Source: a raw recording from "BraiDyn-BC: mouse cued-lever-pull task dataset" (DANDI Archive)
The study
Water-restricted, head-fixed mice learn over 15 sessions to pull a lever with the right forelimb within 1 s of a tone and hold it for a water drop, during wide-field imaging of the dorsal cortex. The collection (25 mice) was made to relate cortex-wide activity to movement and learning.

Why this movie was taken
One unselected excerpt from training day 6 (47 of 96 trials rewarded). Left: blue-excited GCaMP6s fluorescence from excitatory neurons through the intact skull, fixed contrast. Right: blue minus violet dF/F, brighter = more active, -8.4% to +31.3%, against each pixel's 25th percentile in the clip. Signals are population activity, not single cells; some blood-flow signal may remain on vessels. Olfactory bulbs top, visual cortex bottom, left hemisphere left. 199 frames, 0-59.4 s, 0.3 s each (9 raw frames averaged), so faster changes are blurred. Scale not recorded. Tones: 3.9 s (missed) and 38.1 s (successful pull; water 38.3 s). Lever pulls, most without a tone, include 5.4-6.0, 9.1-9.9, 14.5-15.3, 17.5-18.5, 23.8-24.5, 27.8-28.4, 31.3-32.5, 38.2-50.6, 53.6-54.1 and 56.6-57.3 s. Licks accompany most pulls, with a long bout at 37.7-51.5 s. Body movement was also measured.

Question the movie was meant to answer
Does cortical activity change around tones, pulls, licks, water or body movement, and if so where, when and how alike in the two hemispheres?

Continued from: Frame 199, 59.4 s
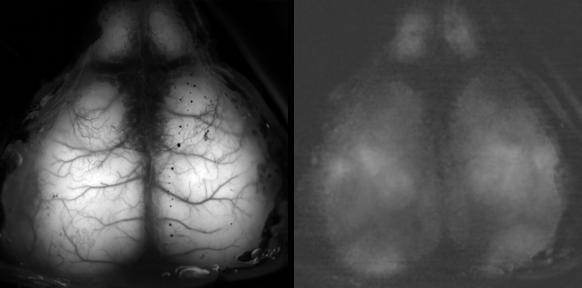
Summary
Excitatory neurons across the dorsal cortex alternated between shared active states and bilateral lows, with regional patterns on top. Callosal links and shared arousal or movement inputs probably kept the hemispheres in step; largely bilateral fluctuations are also usual in awake mice at rest [PMC6510533]. Activity was patchy at 0.0 s and widespread by 4.2 s, a rise that began before the missed tone and spread as licking started. Every pull bout, including short ones at 11.4, 21.3 and 58.9 s, came with limb activity on both sides, often with frontal motor cortex. After release, frontal cortex usually faded first while limb, posterior or olfactory-bulb activity persisted (6.6, 25.2, 29.1, 33.0, 55.2 s). Deep lows often followed (17.1, 20.7, 30.0 s). Before the successful trial, frontal and lateral cortex rose from 36.3 s, and limb cortex joined by 38.1 s. During the long hold, activity moved from limb and orofacial areas (39.3 s) to a frontal-lateral pattern (48.6 s), then to a cortex-wide surge with strong body movement (50.1-51.9 s). By 59.4 s a final short pull had reactivated the cortex.

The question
Largely yes for movement, no for the tone. In limb cortex, each separate pull bout after the first came with a rise of about 7-27% on both sides (for example 9.9, 18.3, 32.1, 57.0 s), and most of these bouts included licks, so the two cannot be separated. Limb activity followed body movement over 2 s bins (correlation about 0.75), frontal activity less (about 0.45). Left forelimb bias is clearest at 18.3 s, present at 6.0 and 28.2 s, partly pre-existing at 9.9 s, and absent at others (32.1, 57.0 s); otherwise the hemispheres were closely alike. Frontal rises preceded some pulls (23.4, 30.6, 36.3 s) but not others (17.1, 27.6, 53.4 s). Tone effects remain unresolved: there were two tones, and activity rose before both (3.6, 36.3 s). Water overlaps with pulling and licking, and patterns change during continuous licking (39.3-50.1 s), so neither sets the pattern alone.

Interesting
1. Sensory-weighted phase after release. Frontal cortex peaked before the olfactory bulbs in all ten separate pulls checked here, and in nine of ten in this mouse's day 2 clip; limb and posterior activity also tended to peak late. This could reflect postural feedback and sniffing. I am sure of the sequence, less of its cause, since licking often stops near release and the blood correction enlarges some late limb foci. Aligning many releases with paw tracking and breathing would test it.

2. Fast bilateral lows with different routes. The 17.1 s low began posteriorly, whereas at 30.0 s posterior cortex was relatively spared. Raw and corrected fluorescence fall together in frontal and forelimb cortex, so blood signal explains little of these lows. Equally fast drops occur in another mouse that neither pulled nor licked, so they need not follow a movement. Shared drive may be withdrawn along different paths. Recording spikes and pupil size would test this.

3. Frontal-lateral state with weak limb activity. It appears before the tone with almost no body movement (36.6-37.2 s), and during the hold with licking (48.6 s). It could mean whisking; confidence is low, and before the tone the limb silence is partly made by the blood correction. Whisker video and barrel-field mapping would test it; trimming whiskers should weaken the lateral foci.

